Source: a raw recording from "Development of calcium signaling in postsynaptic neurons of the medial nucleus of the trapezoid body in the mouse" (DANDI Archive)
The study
The medial nucleus of the trapezoid body (MNTB) is an auditory brainstem relay of glycinergic neurons, each driven by a giant glutamatergic synapse, the calyx of Held. The authors image calcium in slices from mice aged one day to three weeks, spanning hearing onset at about day 12, while giving transmitter receptor agonists or trains of electrical stimuli, to ask how calcium signalling changes with development.

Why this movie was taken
It is one of many recordings across ages and stimuli; the same session also holds 10 and 50 Hz files. The slice is from a female mouse at postnatal day 21, stimulated at 100 Hz; stimulation times are not stored. Left: widefield GCaMP fluorescence (brighter when calcium rises), not corrected for bleaching or motion. Right: dF/F against each pixel's running 40 s median after linear detrending, from -2.7% (black) to +8.1% (white), dark grey meaning no change; slow or sustained changes are suppressed. Paired light and dark edges suggest tissue movement; horizontal bands or uniform shifts may be optical. The clip runs 0 to 192.1 s, about 2 s per frame (every second raw frame, from an excerpt), pixels binned 4x4. Scale and genotype are not given; the picture may be rotated or mirrored.

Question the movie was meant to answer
Does calcium in MNTB cells change during a recording with 100 Hz stimulation at this age and, if so, when, where and for how long?

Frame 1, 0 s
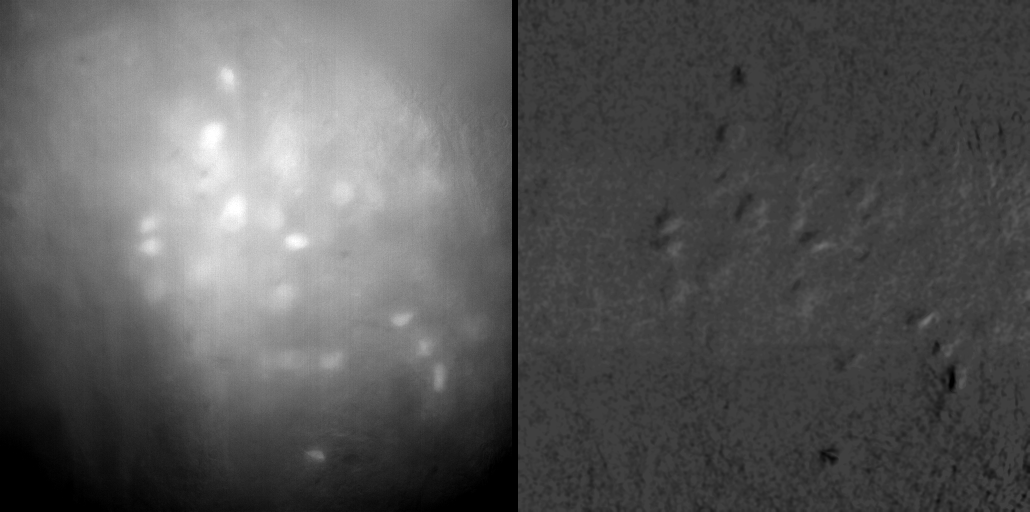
The slice holds principal neurons of the MNTB, glycinergic cells that turn excitation from the opposite ear into precisely timed inhibition for neighbouring auditory nuclei. Each is normally driven by one calyx of Held, whose many release sites deliver enough glutamate to fire the cell almost spike for spike. At postnatal day 21, over a week after hearing onset, other work describes fast AMPA currents, reduced NMDA receptor input, strong potassium currents and brief spikes, all of which limit calcium entry per spike. A 100 Hz train is well within the synapse's range, so it tests whether calcium entering through voltage-gated channels and glutamate receptors still outpaces buffering and extrusion.

About fifteen compact GCaMP-bright profiles, probably cell bodies, stand out from a diffuse glow of neuropil and out-of-focus cells. Their unequal brightness could reflect expression, depth, resting calcium or cell health, so it does not identify active neurons. The cells show no clear calcium rise now: most of the tissue sits near its running baseline, and many somata carry a dark edge beside a light one, as expected if the slice is slightly displaced from its usual position. A response to stimulation should instead brighten whole somata, rising quickly and decaying over seconds.

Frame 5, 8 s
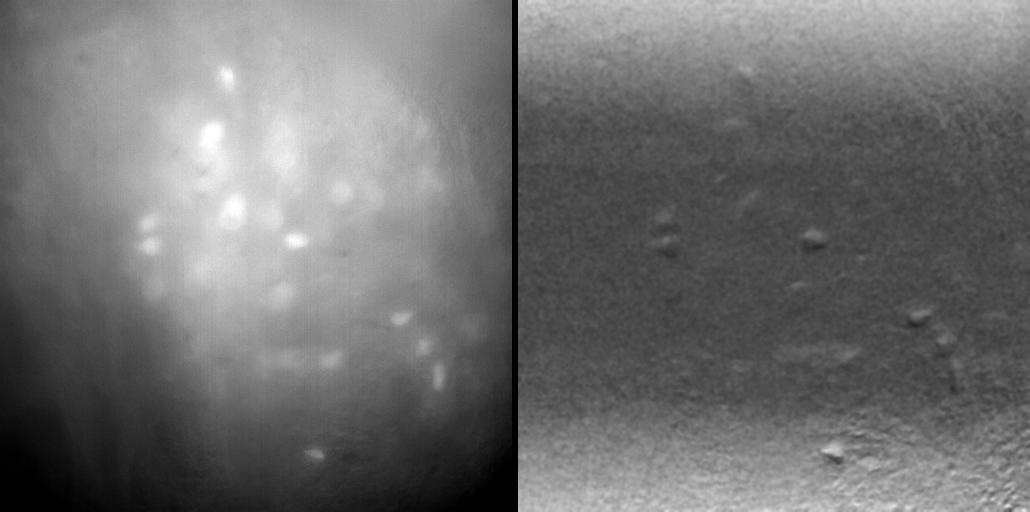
The MNTB neurons show no convincing calcium response over these 8 s. The paired edges on their somata faded by about 4 s and returned by 8 s with a different orientation, light along one side and dark along the opposite side. That fits a slice drifting through its usual position and out the other side, whereas calcium entry should brighten each soma throughout. A few cells, including the isolated one at the dim margin, look mostly light, but they carry the same edge, so a small rise there cannot be separated from movement.

The strong dimming and later brightening also say little about the neurons: they fill straight bands across the whole field, crossing cells and cell-free tissue alike, so they are probably optical. Either the train has not begun, or it is not recruiting these cells, or calcium per spike is too small or brief to detect here. These frames cannot tell which.

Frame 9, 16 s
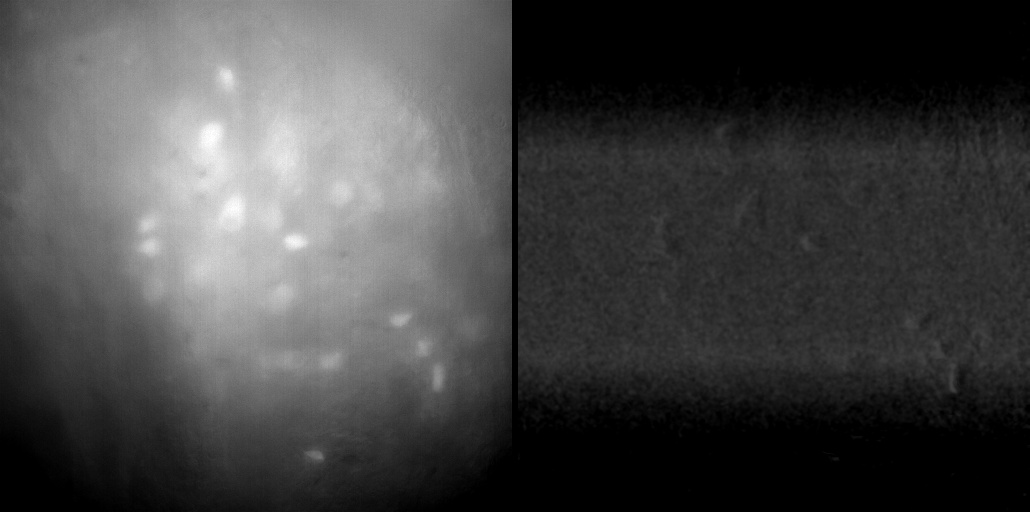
The MNTB neurons still show no calcium rise that can be tied to firing. The light-and-dark edges on their somata held steady to 12 s, nearly vanished together by 14 s, and came back faintly at 16 s turned sideways, clearest on the lowest cell of the lateral group. Cells driven by separate calyces would be unlikely to change in this coordinated, directional way, so slice drift remains the better explanation. The isolated cell at the dim margin lost its lightness along with the other cells' edges, which makes a real calcium rise there less likely.

Between 14 and 16 s both margins of the tissue fell abruptly below baseline while the middle dimmed only slightly. This is not a credible calcium fall, because it follows straight bands rather than cells and is probably a change in illumination. Central somata did not brighten against their surroundings, but a small response at the margins would now be hidden, and a very brief one could fall between frames.

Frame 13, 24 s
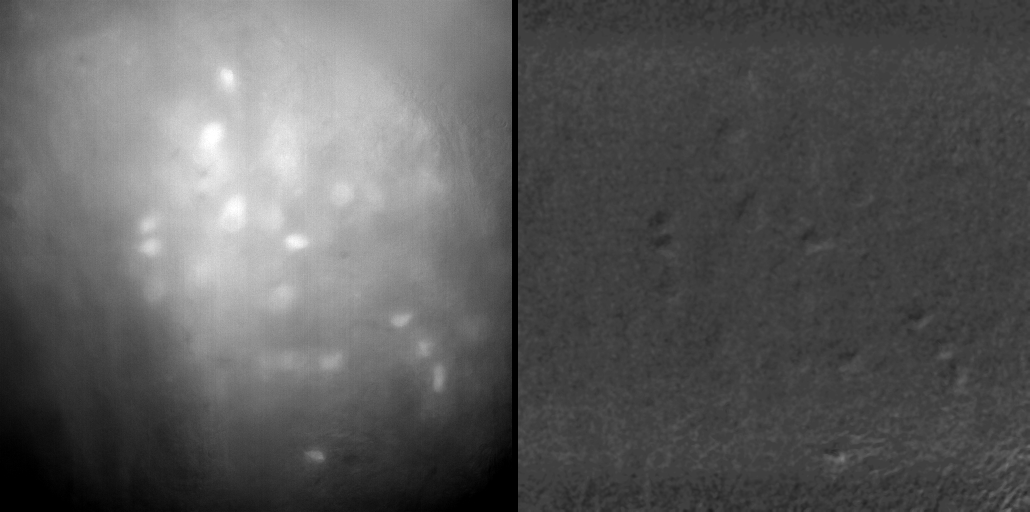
The MNTB neurons still give no convincing calcium response. Their edges faded until 20 s, then reappeared at 22 s and strengthened by 24 s in a new orientation, with dark and light sides on opposite flanks of several somata. The fine, fibrous texture of the dim margin became rippled at the same time. Cells and surrounding tissue shifting together point to renewed slice movement, whereas calcium entering during a train should brighten whole somata.

The isolated cell at that margin looks light again, but it has a dark flank and lies within the rippled tissue. The neighbouring pair at the opposite side of the cell group looks mainly dark, which probably reflects displacement or slight defocus rather than calcium extrusion, since no rise came before it.

Both margins returned close to baseline between 20 and 24 s, in straight bands again, so this is not a tissue-wide calcium rise. The marginal cells can now be judged again, but a response there between 16 and about 22 s could have been missed.

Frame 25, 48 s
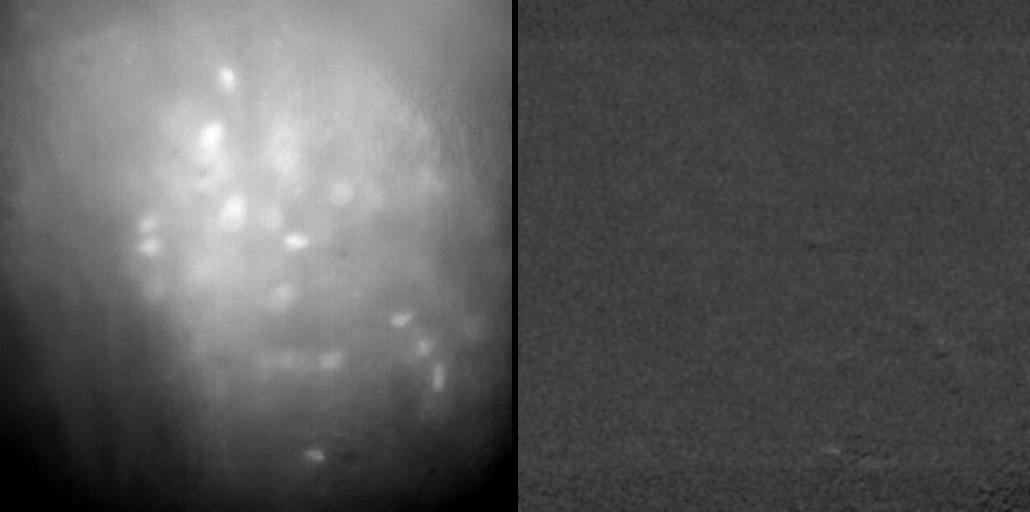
The MNTB neurons stay quiet, with no whole-soma calcium rise in the frames from 24 to 48 s. Slice displacement was strongest at 28 and 30 s, when dark and light flanks sharpened on the paired cells, the elongated cell and the lateral group together. The edges largely faded by 32 s and were almost gone at 38, 40 and 44 s, but returned on the same cells at 42 s and again at 46 s. This waxing and waning within 2 s is too fast and too directional for GCaMP in separately driven neurons. The nearly still moments give the clearest view so far, and no soma stands out from its surroundings.

Silence is plausible without stimulation: slicing removes cochlear drive, so the calyces have little reason to fire. It could equally reflect severed or unrecruited axons, or calcium entry too small to detect. The marginal darkening at 28 s and the lightening at 36 and 44 s again follow straight bands, so they are probably optical. A response in marginal cells near 28 s could have been hidden, and a brief one elsewhere could fall between frames.

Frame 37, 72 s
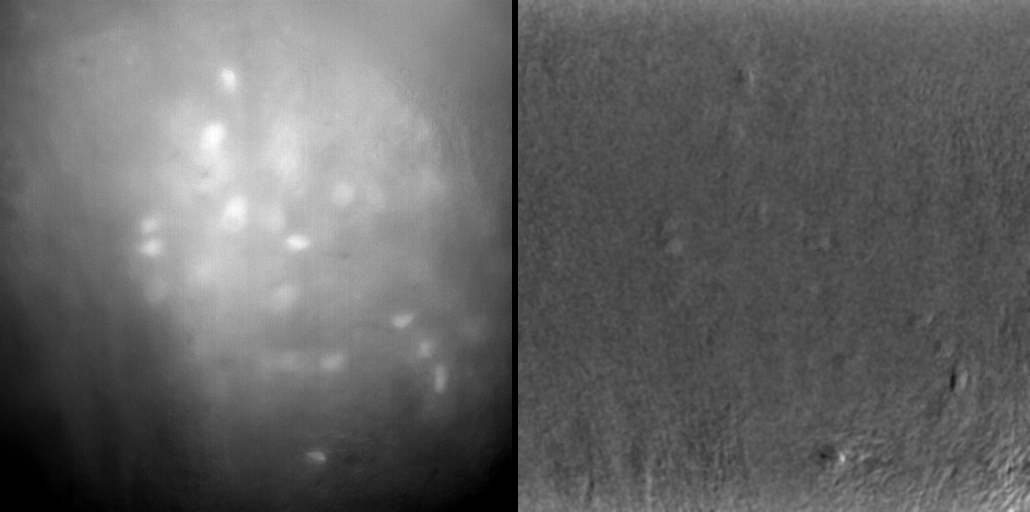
The MNTB neurons again show no calcium rise separable from slice movement. The best views are at 58 and 60 s, when the faint edges of 52 and 56 s had nearly gone and no soma stood out. By 64 s almost every visible cell had gained a light flank and an opposite dark one, and this grew to a peak at 70 s. By 72 s the whole slice had jumped back the other way, the pattern largely collapsed, and the lowest lateral cell and the isolated marginal cell had reversed polarity. Synaptic calcium entry would not move a cell or reverse its flanks.

The whole field brightens by about 2% at 68 s, stays up at 70 s and is falling by 72 s. This is the nearest thing to a collective response, but somata gain no more than the tissue around them, and the brightening extends into cell-poor margins, so changing illumination is likelier than synchronous firing or neuropil calcium. A field-wide calcium rise that spared no tissue would look similar. The missing response still cannot distinguish an absent train, unrecruited axons or calcium entry too small to detect.

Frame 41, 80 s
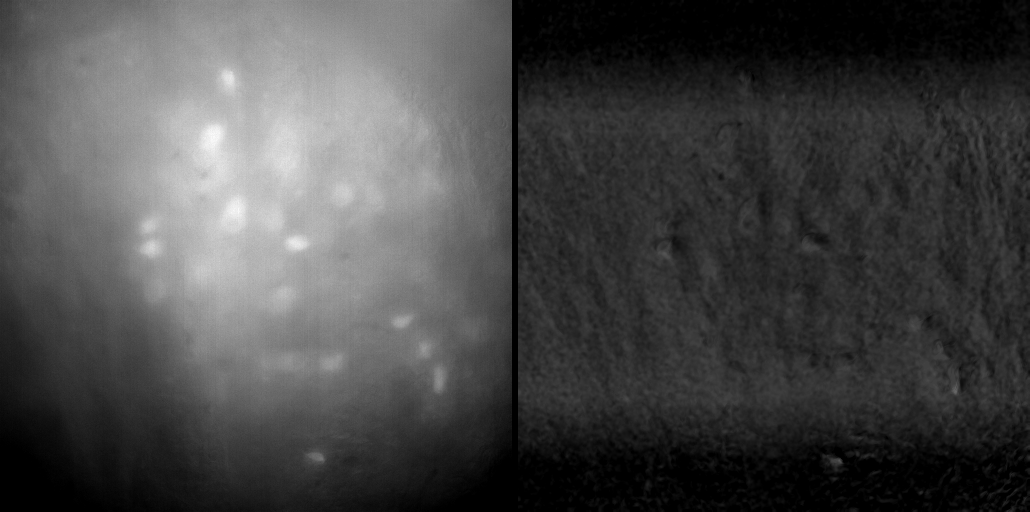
One dim, blurred profile beside the paired neurons lightens at 74 s and peaks at 76 to 78 s, about 1% above its surroundings, then fades by 80 to 82 s. A rise and decay over several seconds is what a small calcium transient would look like, but it began just after the slice had jumped, a dark patch lies beside it, and other cells changed sharpness at the same time: the paired and nearby central somata became slightly crisper, while lower central and lateral ones blurred. A tilt or change of focal depth therefore explains it better, though calcium in that one cell is not excluded. No other MNTB neuron shows a rise that could be attributed to a train.

From 76 s the tissue between cells gains dark streaks, and by 80 s a few central somata show faint light rims around darker centres. GCaMP is usually largely excluded from the nucleus, so rims could report cytoplasmic calcium, but their faintness and the streaks also fit refocusing. The streaks may be axon bundles; nothing here identifies them. At 80 s both margins drop in straight bands 2 s after lightening, probably optically, and could hide small responses.

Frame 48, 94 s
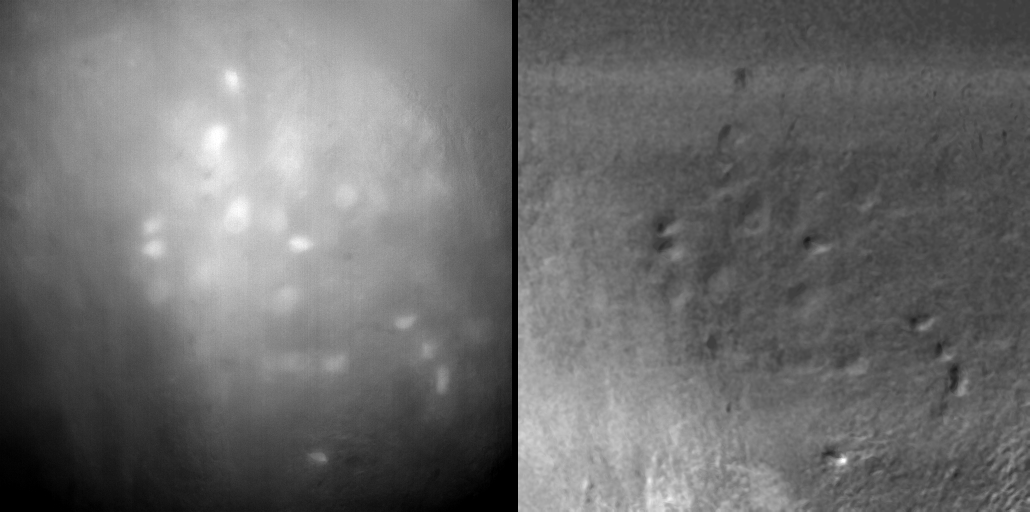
The tissue at the dim, cell-poor margin beside the paired neurons brightens broadly at 94 s. Calcium entering axons, fine dendrites or glia could produce such a diffuse signal, but a train should also engage the calyx-driven somata. Those somata, including the pair at the edge of the bright area, show only dark flanks opposite light ones and gain nothing over their surroundings. The brightening grades smoothly across the whole field, from over 3% on that side to under 1% on the other, and adds similar light to bright and dim tissue at the same distance, so stray or uneven light is likelier than calcium. Light streaks and a rounded light patch had already appeared in this margin by 86 s. Whether the rise persists and decays will help decide.

The MNTB neurons lost almost all their edges at 82 s, including the faint rims, which supports focus change over cytoplasmic calcium. From 84 s the flanks returned and strengthened as the cells shifted together toward the lateral group. Both margins were deeply dark at 82 to 84 s, near baseline at 86 s, dark again at 88 s and recovered by 92 s, so responses there could have been hidden.

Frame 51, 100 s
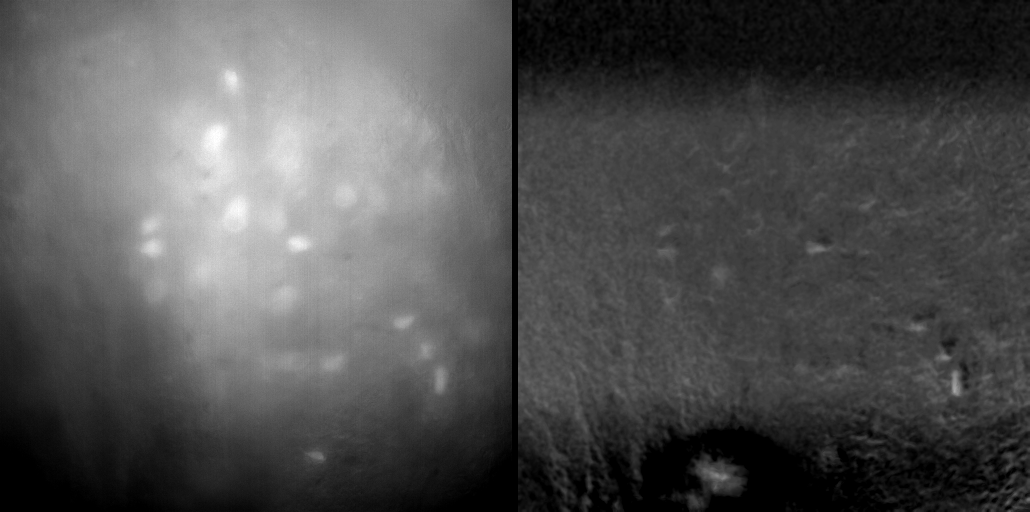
The dim margin that brightened at 94 s is not behaving like responding neuropil. The brightening spread over the whole field, reached about 2.4% in the soma-rich middle at 98 s and had mostly gone by 100 s; somata and tissue between them rose alike. By 98 s part of the margin had become a broad dark ring around a light core, several somata wide and still present at 100 s. No matching cell stands out in the fluorescence, and calcium spreading through axons or glia would hardly push a smooth ring so far below baseline. A bubble or out-of-focus debris bending or blocking light is likelier, and may have caused the brightening too.

The MNTB neurons' edges turned sideways at 96 s and largely faded by 98 s. Two profiles then stay light once displacement is allowed for: the lowest lateral cell, about 1% above its surroundings at 98 and 100 s, and the dim, blurred profile near the pair, slightly less. Small calcium rises in both are possible, but the lateral cell also became crisper as its neighbour darkened, and most cells share no such rise, so a focus change is likelier. Both margins are dark at 100 s, hiding responses there.

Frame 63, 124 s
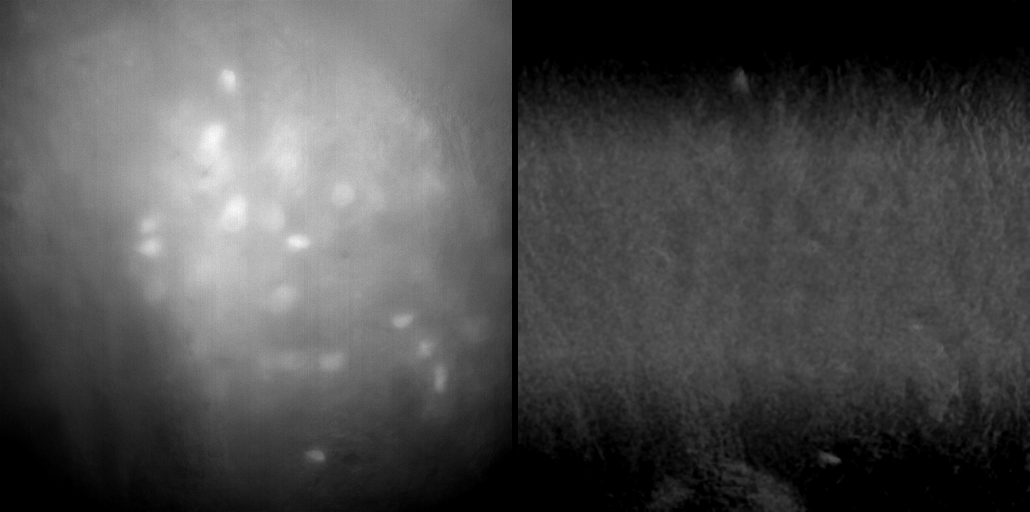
The central MNTB neurons still show no calcium rise that can be tied to a train. Their flanks were strong at 104 s, faded by 108 s, returned reoriented at 112 to 116 s, then almost vanished at 120 and 124 s, when no central soma stood out. The blurred profile near the pair and the lowest lateral cell both lost their lightness between 102 and 106 s. Decay over a few seconds could follow a small calcium transient, but they faded together as the slice moved on and the lateral cell lost its extra crispness, so refocusing remains likelier.

Two other cells merit caution. The isolated marginal cell stays light from 108 s and the cell at the opposite end of the group from about 112 s, even as other edges fade. Sustained calcium could do this, but both began as partial crescents and lie where optical changes are largest, so focus or displacement is likelier.

The dark ring slid out of view by about 116 s, leaving a light halo. That supports a drifting bubble or debris over calcium spread. Both margins are deeply dark again at 124 s in straight bands, probably optically.

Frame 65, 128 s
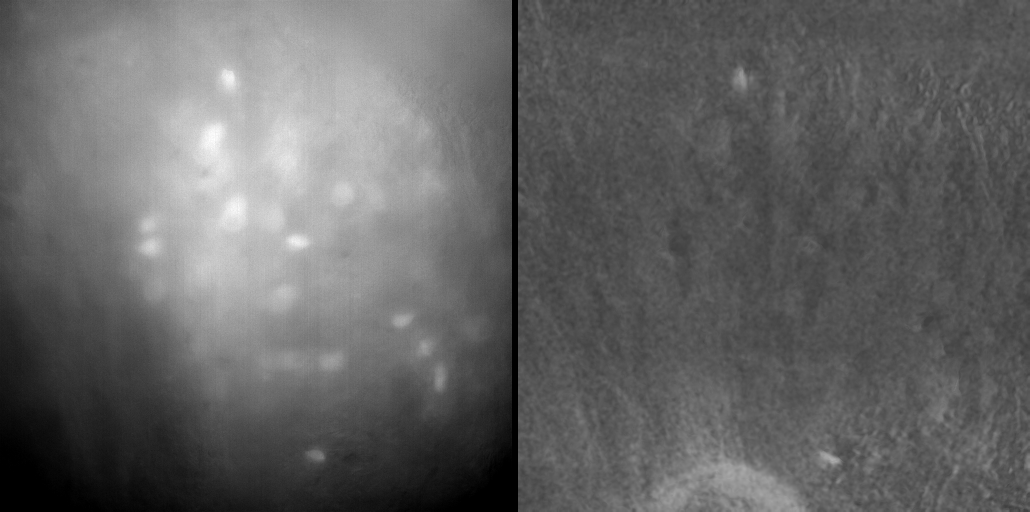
The MNTB neurons still show no calcium response to a train, and the two cells I flagged as cautionary now look more like displaced tissue. At 128 s the isolated marginal cell and the cell at the opposite end of the group remain light, but in both the light part sits toward the same side of the soma. The end cell has a dark opposite flank, and dark patches lie on that same side of the paired neurons and of a lateral cell. A shared direction fits a small slice shift, perhaps with defocus; a sustained calcium rise in those two cells is not excluded.

Both tissue margins stayed deeply dark at 126 s, then returned to baseline together within 2 s while central somata gained no signal. Calcium entry would not end at straight boundaries, so a switch in illumination is likelier. The light arch at the dim margin persists, still matching no cell. Marginal responses before 128 s could have been hidden.

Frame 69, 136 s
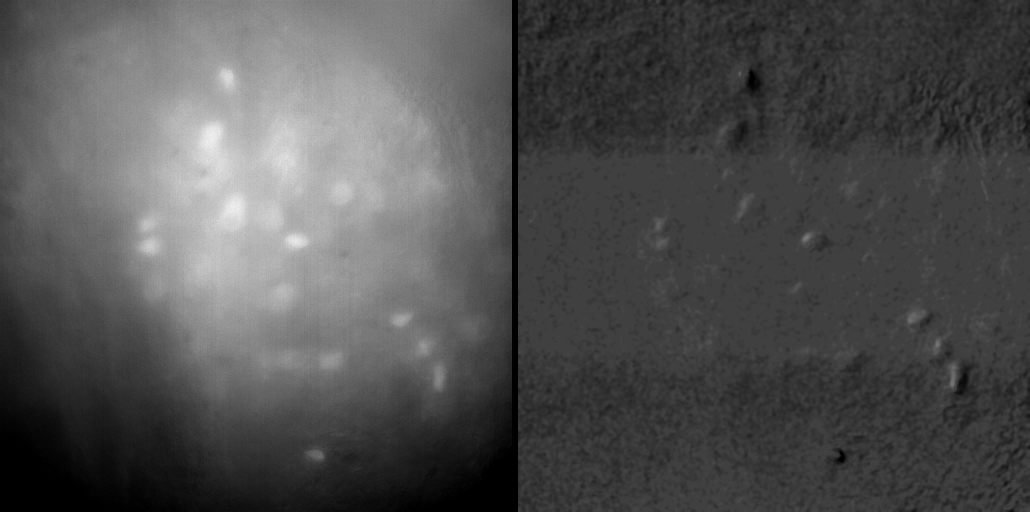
The MNTB neurons still show no calcium rise that can be tied to a train, and the two cautionary cells now fit displacement better than sustained calcium. The isolated marginal cell and the end cell stayed light to 130 s, faded at 132 s and carried strong dark crescents by 136 s. Calcium clearance would return a soma toward baseline; a raised running baseline could deepen that fall but would not readily make a one-sided crescent. Light flanks grew on the elongated cell and lateral group from 134 s, with clear dark opposite sides on the elongated cell and the lowest lateral cell by 136 s, as these somata shifted slightly together.

The paired neurons lightened at the same time without an obvious dark partner, but allowing for the shift they held steady against their surroundings to within about 0.2%, so displacement explains this too. From 134 s the fluorescence of the whole field begins to fall, by nearly 2% at 136 s, in cells and neuropil alike. Both margins jumped above baseline at 132 s and below it by 136 s in straight bands, probably optically, hiding small responses there. The light arch was lost at 132 s, as expected of something other than responding neuropil.

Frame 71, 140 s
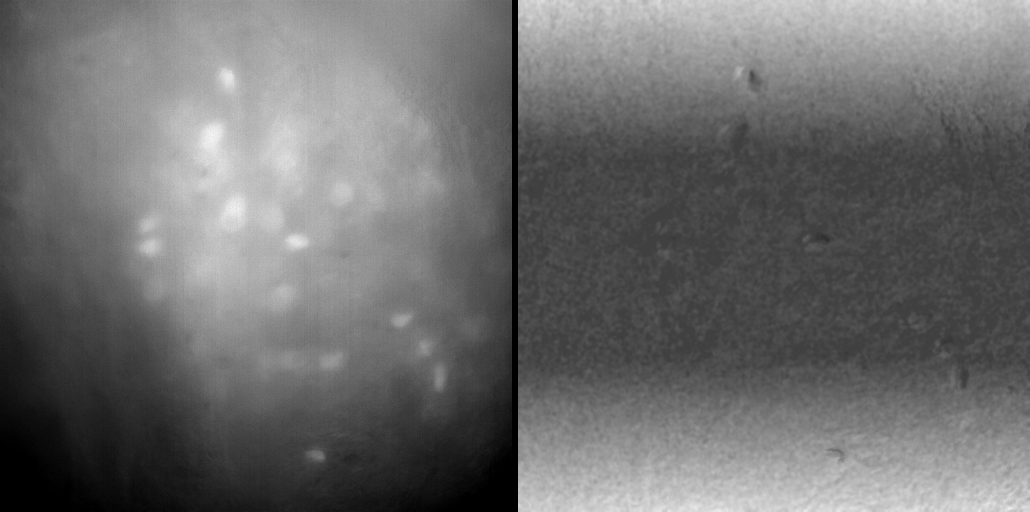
The MNTB neurons still show no calcium rise that can be tied to a train, and the paired cells' lightness at 136 s now fits slice movement better. The slice stayed displaced at 138 s, when the elongated cell, the lateral group and the isolated marginal cell all carried light flanks with dark ones on a shared opposite side. By 140 s most of these edges had faded together, and the paired neurons no longer stood out. Allowing for the shift, the pair neither rose nor fell measurably against the surrounding tissue, so a transient there is unlikely unless it was well under 1% or fell between frames.

At 140 s both tissue margins rise far above baseline within 2 s, while the soma-rich middle stays near it. Neuropil calcium would be expected to follow fibres and involve calyx-driven cells. Instead, the rise forms straight, graded bands, and the isolated cell within one shows only a thin dark arc. Changing illumination is likelier, though it could hide small marginal responses.

